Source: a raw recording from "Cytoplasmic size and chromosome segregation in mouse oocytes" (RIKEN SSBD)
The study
The authors halve or double the cytoplasm of mouse oocytes, film them alongside controls, and ask whether cytoplasmic volume influences the spindle, chromosome behaviour and the timing of division in meiosis I.

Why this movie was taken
It is one of many recordings made to compare oocytes of different cytoplasmic size. Whether this oocyte is halved, doubled or a control was not recorded. Left panel: confocal fluorescence, a maximum projection of 11 planes 4 µm apart. The archive names no markers: green (EGFP channel) is probably spindle microtubules and magenta (mCherry channel) probably chromosomes, both inferred. Right panel: transmitted light, middle plane only. 200 frames, about 4.87 min apart, from 0 to 968.8 min; the meiotic stage at the first frame is not recorded. Scale 0.119 µm per pixel, field 53 µm, so the whole oocyte may not be in view. Jumps of the whole field are probably the microscope re-centring on the chromosomes. Images are smoothed (gamma 0.8) with one fixed contrast per channel; a weak channel can show mostly background, and bleaching is uncorrected. 22 frames are missing and black. Depth is lost in the projection.

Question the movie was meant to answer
How do the two fluorescent signals and the oocyte's appearance change over the recording, and when, if at all, does the oocyte divide?

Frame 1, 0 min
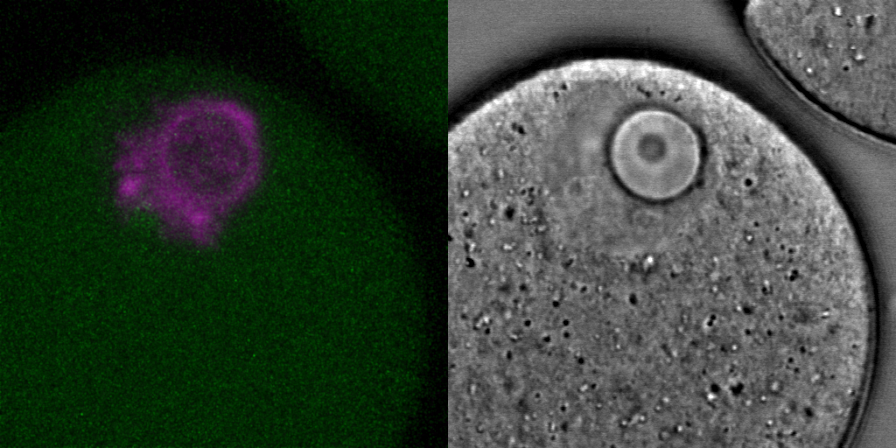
This is a fully grown mouse oocyte, with part of a neighbouring cell beside it, at or very near the end of prophase I arrest. Such oocytes hold their paired homologous chromosomes in a large nucleus, the germinal vesicle. When Cdk1 activity rises, the nuclear envelope breaks down, the chromosomes condense, and microtubules build a spindle without centrioles. Actin then moves the spindle to the cortex, and anaphase sends half the chromosomes into a small polar body. The study asks whether cytoplasmic volume, which dilutes or concentrates nuclear and checkpoint factors, changes how well this works.

Here the nucleolus is still intact as a smooth, refractile sphere about 10 µm across. The probable chromosome marker rings it and forms clumps to one side, resembling the "surrounded nucleolus" chromatin of oocytes competent to mature. A granule-free zone around the nucleolus, lying off-centre near the cortex, marks the germinal vesicle's territory. Its boundary is indistinct, so the envelope could be intact or just breaking down. The probable microtubule marker is diffuse through the cytoplasm, with at most a faint patch beside the chromatin and no spindle. The next telling events should be loss of the nucleolus and microtubule assembly around the chromosomes.

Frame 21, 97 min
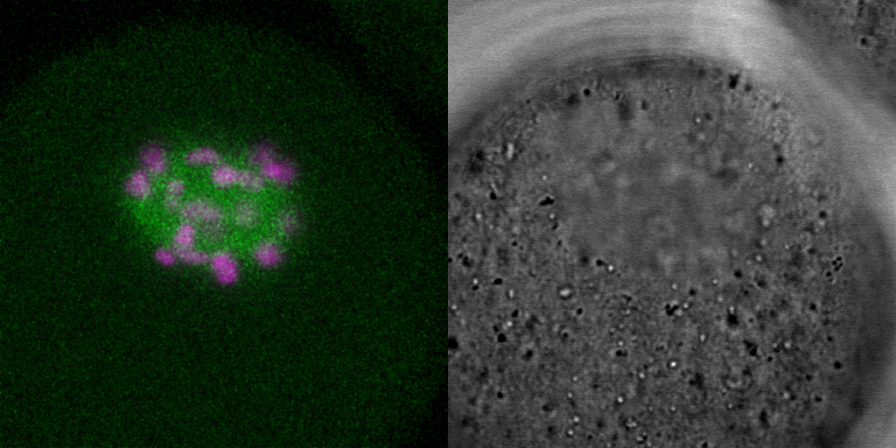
The oocyte has resumed meiosis and reached early prometaphase I, with its chromosomes individualised on a growing mass of microtubules. At 15 min the nucleolus was still intact within a clear, scalloped germinal vesicle territory. By 19 min it had gone and the chromatin ring had collapsed into a dense cluster, so nuclear breakdown was probably complete or nearly so between these times, a useful zero for timing division.

Microtubule signal appeared at the cluster as a trace by 29 to 34 min and was strong by 49 min, which supports the inferred marker. In mouse oocytes, Ran-GTP around chromatin and acentriolar organising centres drive this assembly. As the mass expanded, the chromosomes spread apart. Now many lie around its rim, while those seen within may sit on its upper or lower surface. Microtubule motors probably push the arms outward. Granules are excluded from this region.

The mass has no clear poles. It was elongated, about 24 by 16 µm, from 73 to 92 min and now measures about 22 by 16 µm, so it is either rounding up or turning in depth. It has also left the cortex: its nearest chromosomes lay 3 to 5 µm from the visible outline at 39 to 58 min and lie about 13 µm away now. Actin-based activity that centres large objects in mouse oocytes could contribute (PMC7054987), but it is reported to be much slower in meiosis I, so a change of imaged depth probably exaggerates the move.

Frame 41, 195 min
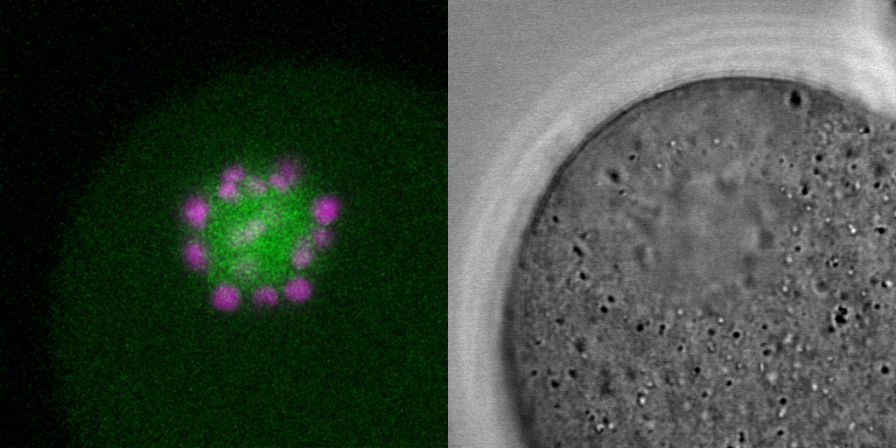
The chromosomes are probably settling into a prometaphase belt, a ring around the middle of the young spindle, which we now seem to view nearly end-on. At 112 and 131 min a lobe of microtubules stuck out on one side, largely free of chromosomes, as an obliquely seen spindle end would. By 161 to 195 min most visible chromosomes form a ring about 17 µm across around a rounder microtubule mass, with only a few faint ones inside.

In mouse oocytes, chromosomes gather on the spindle surface before stable end-on kinetochore attachment, and the belt positions them for biorientation. A spindle turning toward the optical axis would explain the rounder outline, but the projection hides the poles, so a still unpolarised ball with chromosomes on its surface remains possible.

The ring still lies about 10 µm or more from the nearest visible cortex, with no clear approach and no segregation or polar body, so the oocyte remains in meiosis I.

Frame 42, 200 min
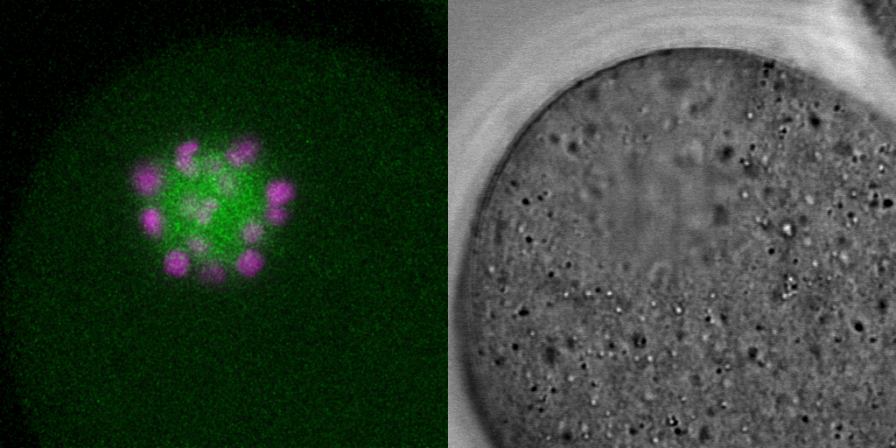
The chromosomes are holding their places on the microtubule mass, and the oocyte stays in prometaphase I. Nine or ten bright chromosome signals keep the same order around the rim, shifting by no more than about 1 µm relative to each other, and the ring still spans about 17 µm. The microtubules show no clear poles. The cortex shifts with the chromosomes, so this is re-centring and the spindle has not migrated; the nearest visible cortex is still about 10 µm away. The different set of granules in view probably reflects a change of focal plane or cytoplasmic stirring.

About five faint chromosome signals now lie inside the ring, one near the centre looking double. Mouse oocytes have 20 bivalents, so the rest may overlap in projection or lie on the mass's upper and lower surfaces. That slightly weakens my belt reading: a partly covered, unpolarised ball fits about as well. Lasting elongation with chromosomes gathered midway would distinguish them.

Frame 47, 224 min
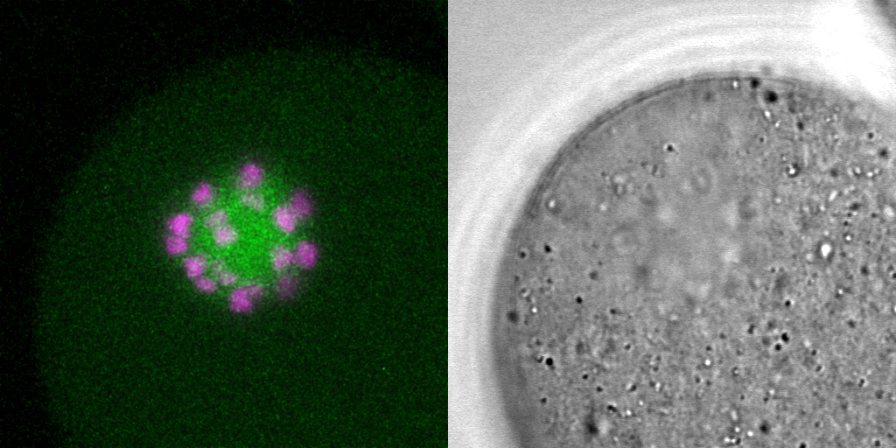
The chromosomes are rearranging on the microtubule mass without yet lining up, so the oocyte remains in prometaphase I. Up to 209 min they largely kept their order around the rim. By 224 min several sit close together along the side facing the nearer cortex, and more signals lie within the outline, some brighter than before. Either individual bivalents slid along microtubules, probably by kinesin or dynein activity, or the whole mass rolled and brought different chromosomes to its edge. The 15 min gap prevents tracing them one by one.

The mass remains about 18 µm across including its chromosomes, with no lasting elongation or distinct poles. Rim and interior chromosomes together fit a chromosome-covered ball somewhat better than a clean belt seen end-on, though a tilted belt remains possible. The nearest visible cortex is still about 10 µm away, so there is no sign of migration or segregation.

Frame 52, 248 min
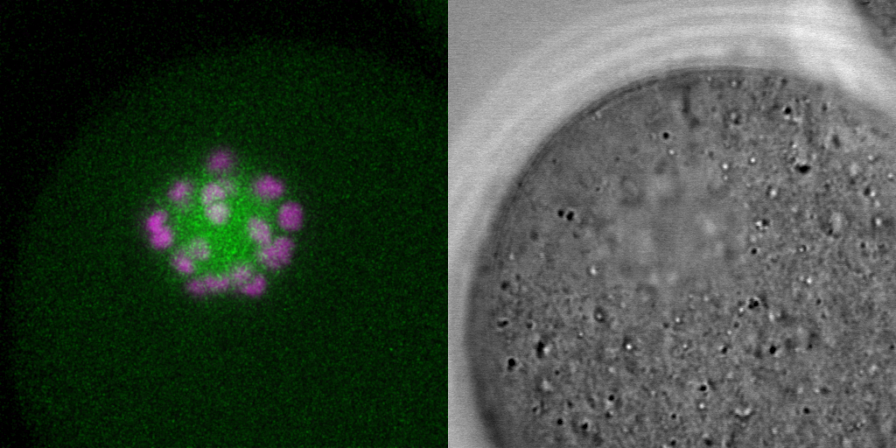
The bivalents keep jostling on the microtubule mass without congressing, so the oocyte is still in prometaphase I, roughly 3.5 to 4 h after nuclear breakdown. That is not obviously late, since mouse oocytes typically take many hours to reach anaphase I.

About eleven signals still ring the mass, and a pair on the side facing the nearer cortex stays together. The few interior signals shift by some 2 µm or more between frames, with one or two alternately near the centre. Individual bivalents, probably carried by motors along microtubules or by the shifting of the microtubules themselves, explain this more readily than rigid rolling of the whole mass, though partial rotation in depth remains possible.

The mass stays about 18 µm across and granule-free, with no lasting poles. Its long-lived round outline still fits either an unpolarised ball or a belt viewed end-on. It remains about 10 µm from the nearest cortex, without migration or segregation.

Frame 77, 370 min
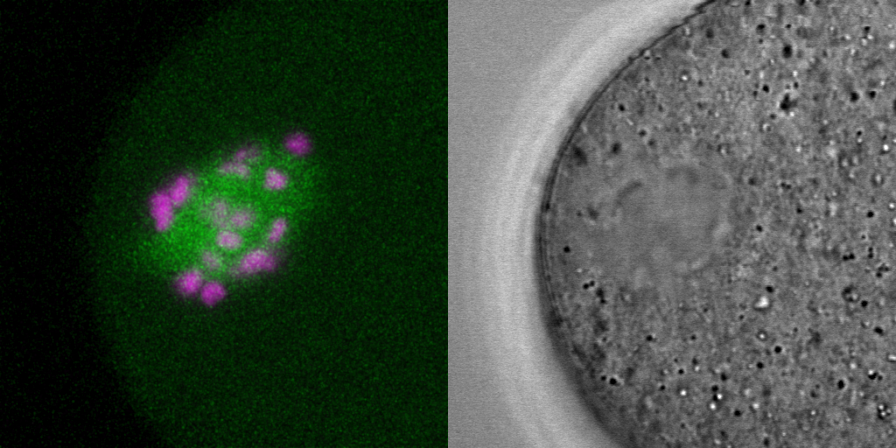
The oocyte is probably now making its spindle bipolar, though the bivalents have not aligned. Until about 341 min the microtubule mass stayed a round ball of about 17 µm while chromosomes kept rearranging on its surface. It lengthened by 351 min and by 370 min was an oval of roughly 24 by 15 µm, with relatively chromosome-poor ends, one pointing toward the cortex. In mouse oocytes, kinesin-5 slides antiparallel microtubules apart and elongates a spherical spindle into a bipolar one (PMC12457643); I infer the same here, about 5.5 to 6 h after nuclear breakdown.

A finished belt spindle tilting into view would show chromosomes midway along the long axis. Instead they are scattered along its length, one near the far end, so my early belt reading now looks less likely than an unpolarised ball. A bipolar spindle with unaligned bivalents, viewed end-on until now, is not excluded, because the mass already had a similar 24 by 16 µm outline at 73 to 92 min.

The closest chromosomes are about 7 µm from the visible cortex, instead of 12 to 15 µm between 248 and 341 min, which could reflect elongation or early migration, or a shifted focal plane. No segregation or polar body is visible.

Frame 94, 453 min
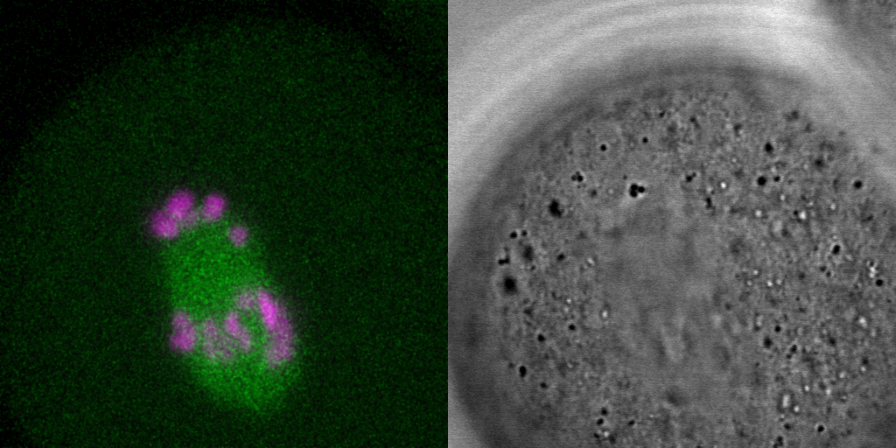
The spindle is now clearly bipolar, but chromosome alignment has split: most bivalents have gathered into a band while four or five sit at one pole. The microtubule mass has lengthened to roughly 27 by 14 µm. At 409 min the bivalents were still scattered, but by 424 min they were sorting into two groups, and by 438 to 453 min the spindle between them was almost clear.

The band lies slightly past midspindle, and several of its bivalents have stretched along the spindle axis since about 399 min, suggesting kinetochores are pulling toward opposite poles. The polar group probably lacks biorientation, with poleward pulling outweighing the forces that carry chromosomes to the equator. Anaphase is unlikely, because the band remains well short of the other pole and the separation was gradual.

At about 7 h after nuclear breakdown, such unaligned bivalents could sustain spindle checkpoint signalling. Mouse oocytes can divide despite rare misaligned bivalents (PMC3898714), yet a single bivalent can delay anaphase in a halved oocyte (PMC3220673), so the effect of four or five is hard to predict.

The whole spindle has also moved inward. Its nearest chromosomes now lie about 17 µm from the visible outline, against 7 µm at 370 min and 10 µm at 409 min, so it did not continue toward that side, and migration in another direction is not excluded.

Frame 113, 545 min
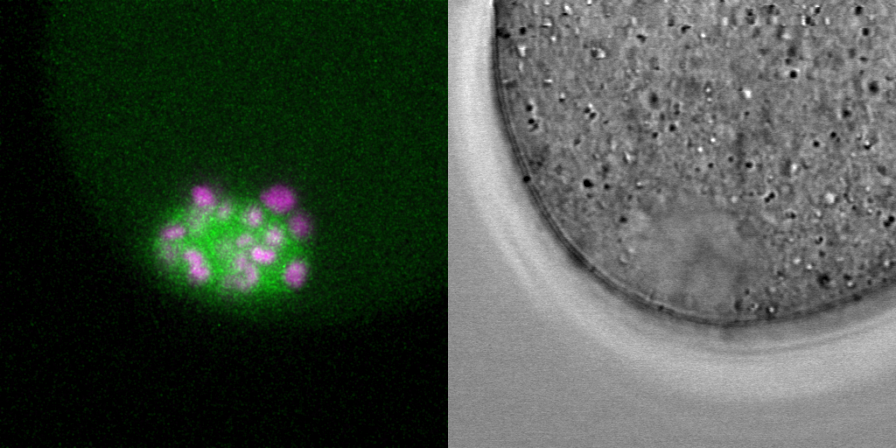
The spindle has crossed toward the opposite side of the oocyte and reached the cortex there with its chromosomes still misaligned. Its band-side pole leads: it was about 6 µm from the cortex at 497 min and within 1 to 2 µm by 526 to 535 min, while the chromosomes as a whole came about 12 µm closer in an hour. In mouse oocytes, a formin-2-dependent actin network drives this movement (PMC6959240), probably here too.

Through 531 min a group of bivalents stayed at the trailing pole and the rest lay nearer the leading one, so the polar group was not rescued. During the approach the spindle outline shrank steadily, from about 28 by 15 µm at 482 min to 20 by 17 µm by 521 min and 20 by 14 µm now, and its microtubule signal brightened by about a third. By 526 min the leading bivalents had opened into a ring, as a band seen obliquely would, and by 545 min bivalents appear throughout. Tilting into depth probably explains most of this, merging the groups in projection, while part of the brightening may come from the spindle lying shallower. Real shortening is possible.

Nearly 9 h after nuclear breakdown there is no segregation or polar body. Checkpoint signalling from the unaligned bivalents may be delaying anaphase.

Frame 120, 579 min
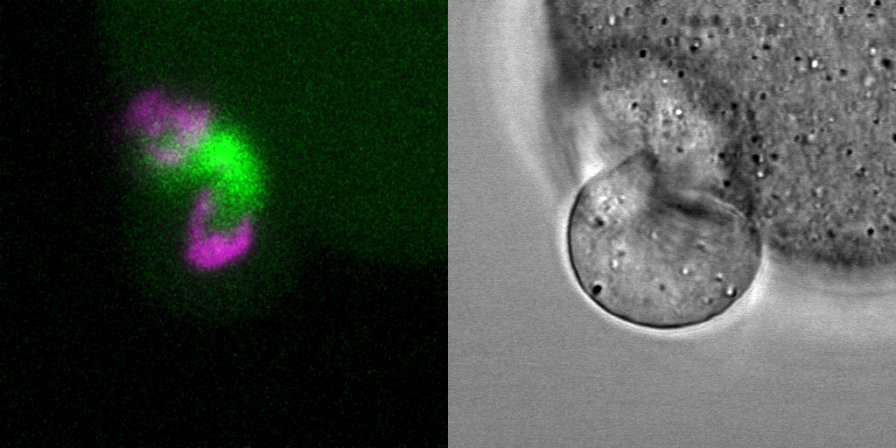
The oocyte has entered anaphase I and its cortex is protruding over both chromosome sets, roughly 9 h after nuclear breakdown. At 555 min the bivalents were still scattered, several at the inner pole. By 565 min the chromosome signals looked finer and more numerous, as when homologues separate, and by 570 min two sets were moving apart while the smooth cortex had bulged within 5 min. Once APC/C destroys securin and cyclin B, separase cuts arm cohesin; the fall in Cdk1 activity also permits furrowing.

One set now lies inside a smooth, rounded lobe about 22 µm across. The other lies about 14 µm away beneath a second, crumpled bulge, so which protrusion will become the polar body cannot be told yet. This fits a late spindle lying obliquely to the cortex, with both ends close enough to act on it. In mouse meiosis II, each chromatid cluster is drawn to the cortex until symmetry breaks and one is discarded (PMC8448345); something similar may be happening here. Microtubules have concentrated between the sets as a bent midzone, which helps direct furrow contraction.

The misaligned bivalents evidently did not block anaphase indefinitely. Stragglers at 570 min and a trailing chromatin arm now suggest lagging, and missegregation is possible, though the projection prevents counting.

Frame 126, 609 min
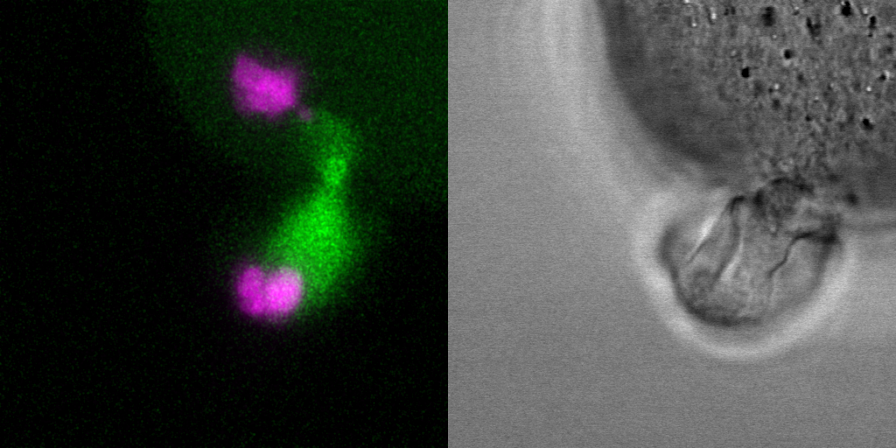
The oocyte has nearly completed first polar body extrusion, about 40 min after anaphase began. One chromatin set now lies in a wrinkled lobe roughly 20 µm across and the other in the oocyte, with their separation increasing from about 14 to 24 µm in projection. The microtubules joining them pinch to about 3 µm at the neck, as expected when the actomyosin ring squeezes the midzone toward a midbody. Final abscission cannot be judged here.

The two protrusions resolved in favour of one. At 584 min both persisted; by 589 min the large smooth lobe had broadened back toward the oocyte, its chromatin drawn inward, while the crumpled bulge held the outer set. That bulge probably became the polar body, and the smooth lobe was a transient protrusion. Spindle rotation, bringing one chromatin set inward and the other outward, probably contributes, and a 15 min gap prevents certainty.

A small chromatin fragment trails the oocyte's set at 609 min, possibly a lagging chromosome or part of one.

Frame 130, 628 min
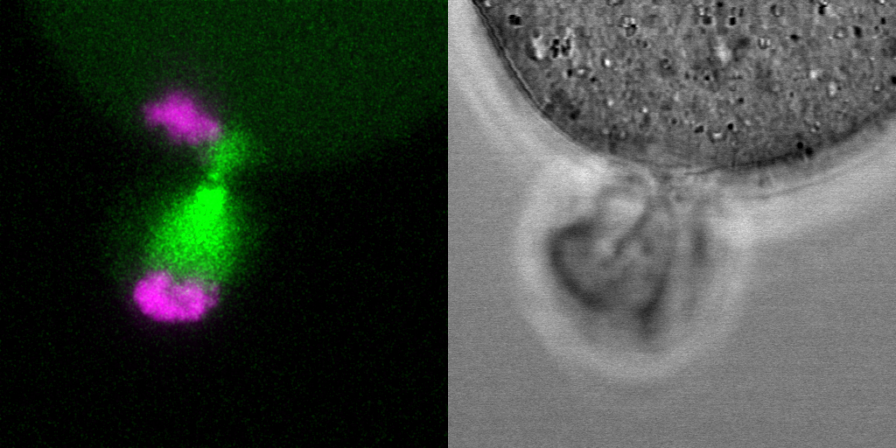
The oocyte is in late telophase I, with its constriction probably maturing into a midbody. The neck narrows to about 2 µm by 628 min, and a dim gap interrupts the microtubules there. In other dividing cells, dense midbody matrix excludes tubulin label from overlapping microtubules, which may explain the gap, though some severing is also possible. A microtubule link still seems to cross it, so abscission is not established.

The midzone straightened by 613 min. The polar body holds a broad cone of microtubules, brightest next to the neck, while the oocyte keeps only a small tuft. Continued bundling or unequal partitioning could produce this asymmetry. The polar body's chromatin forms a crescent facing the microtubules.

Chromatin separation falls from about 25 to 21 µm as the oocyte's set flattens beside the cortex, so spindle elongation has ended, although tilt could contribute. The trailing fragment fades and seems to rejoin the oocyte's set by 628 min, making permanent loss less likely but not excluding missegregation. No metaphase II spindle is visible yet.

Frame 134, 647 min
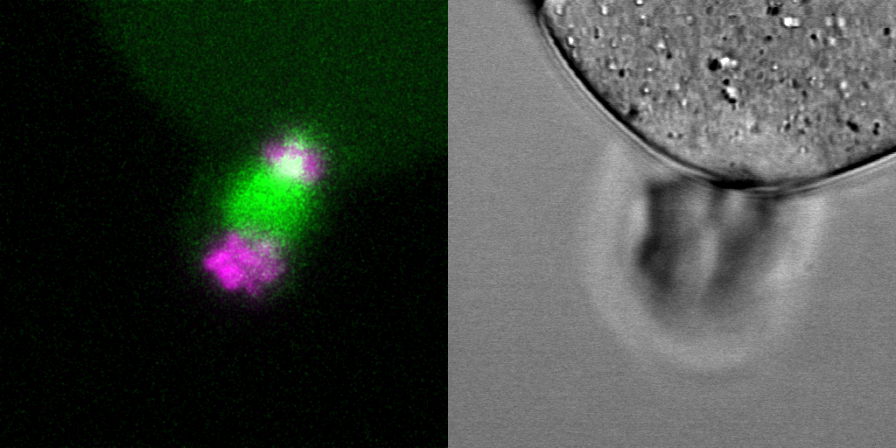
The oocyte is drawing its chromatin back toward the division neck, or the dividing pair is tilting in depth; probably both contribute. The two sets approach from about 21 to 14 µm in projection. Through 638 min the polar body half keeps its length of about 14 to 15 µm, while the oocyte's set moves from roughly 8 to 4 µm from the neck. That favours movement within the oocyte half, or tilting of that half alone, over uniform foreshortening. By 647 min the polar body half looks shorter too, so some tilt is likely.

The oocyte's set is now a compact cluster overlapping the microtubule tip. Mouse oocytes normally enter meiosis II without rebuilding a nucleus, as Cdk1 activity rises again, so this could be the first microtubule assembly around chromatin. However, the projection could simply superimpose the old midzone, and there is no bipolar metaphase II spindle.

The polar body's chromatin loses its crescent shape. The neck is now hidden, so abscission remains undetermined.

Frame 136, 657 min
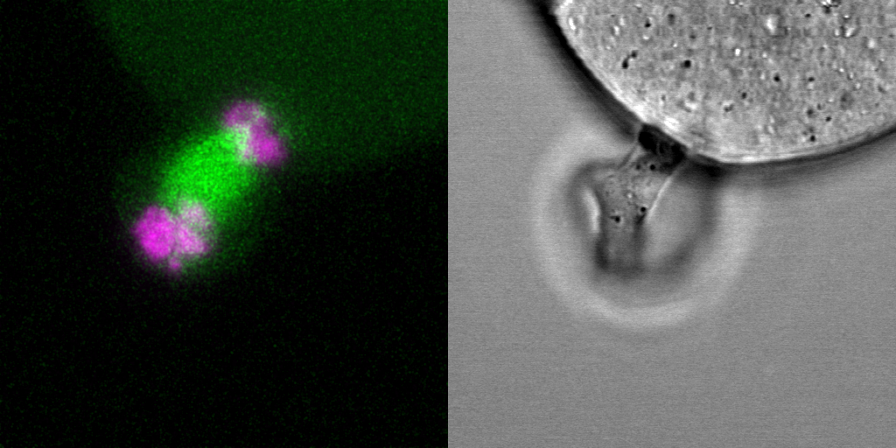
The dividing pair has partly tilted back toward the image plane, and each chromatin set now resolves into two groups. Chromatin separation rises from about 14 to 16 µm, so tilt probably explains part of the earlier shortening, although a small real movement apart is possible.

The oocyte's compact cluster opens into two masses flanking the tip of the microtubule bundle, just inside the cortex. The strong overlap I considered possible new microtubule assembly weakens by 657 min, favouring superposition with the old midzone. There is still no separate metaphase II spindle.

In the polar body, one chromatin mass stays dense while its neighbour is fainter and mixed with microtubule signal. The two may lie at different depths or be compacted differently; counting or judging missegregation is not possible.

The microtubules remain a broad bundle between the sets. The wrinkled, granular polar body tapers to a dark junction on the oocyte, so it is still attached, but contact alone cannot show whether abscission is complete.

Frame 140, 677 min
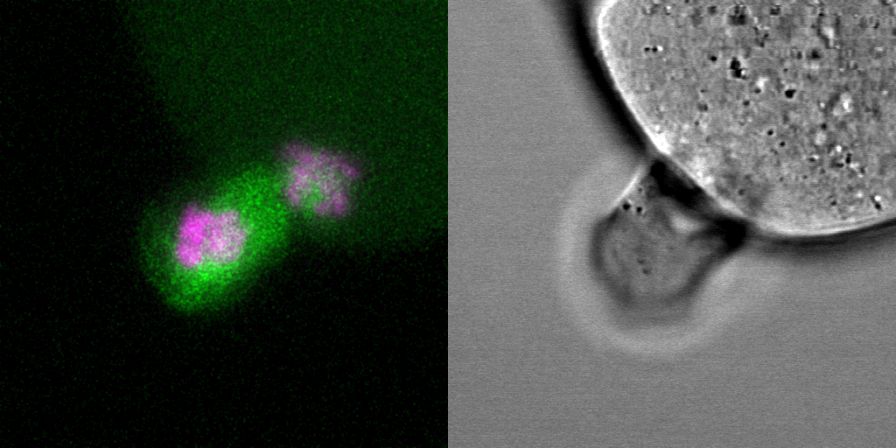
The oocyte is dismantling its anaphase midzone, and the surviving microtubules have been left almost wholly to the polar body. At 657 min they formed a bright bundle between the chromatin sets. By 667 min the bundle tapered to a point at the oocyte's set, and by 672 to 677 min it had dimmed and spread around and beyond the polar body's chromatin, roughly filling the now rounder polar body. Probably overlapping midzone microtubules are depolymerising or splaying, although some rotation in depth could contribute. If much of this signal is marker no longer bound to microtubules, its contrast with the dim oocyte suggests a closed or very restricted bridge, but abscission remains unproven.

The oocyte's chromosomes loosened from two masses into a rough ring about 9 µm across, while the separation of the two sets stayed near 15 to 17 µm. Weak microtubule signal persists within the ring at 677 min, now with little overlap from the midzone, so early meiosis II assembly has become more plausible. No bipolar spindle is visible yet.

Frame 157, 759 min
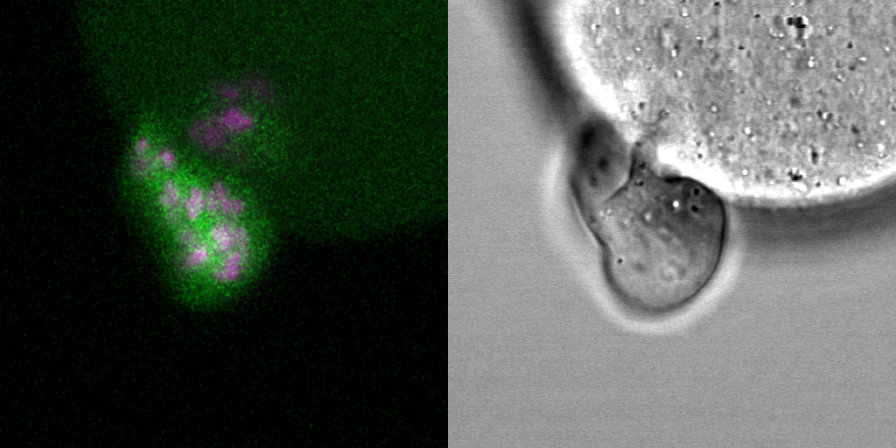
The oocyte's chromosomes have probably begun meiosis II, while the polar body's have unpacked and scattered. At 691 min the oocyte's chromosomes surrounded a distinct microtubule ball about 10 µm across, separate from the old midzone, which strengthens the case for new spindle assembly. They faded by 706 min and vanished by 721 min, then partly returned by 759 min as a dim cluster with weak microtubule signal. The oocyte edge blurred as the polar body sharpened, so they most likely left the imaged depth; whether they form a bipolar spindle cannot be judged.

The polar body's chromatin resolves by 721 min into separate condensed chromosomes in a roughly 10 µm group, showing no sign of interphase nucleus formation. They stay grouped until 745 min, then spread over about 18 µm by 759 min as the polar body extends a lobe along the oocyte surface. Two or more chromosome signals lie in that lobe, and a fold partly separates it from the main body. Cortical contraction probably drives this reshaping, perhaps carrying chromosomes along; a second division is not established.

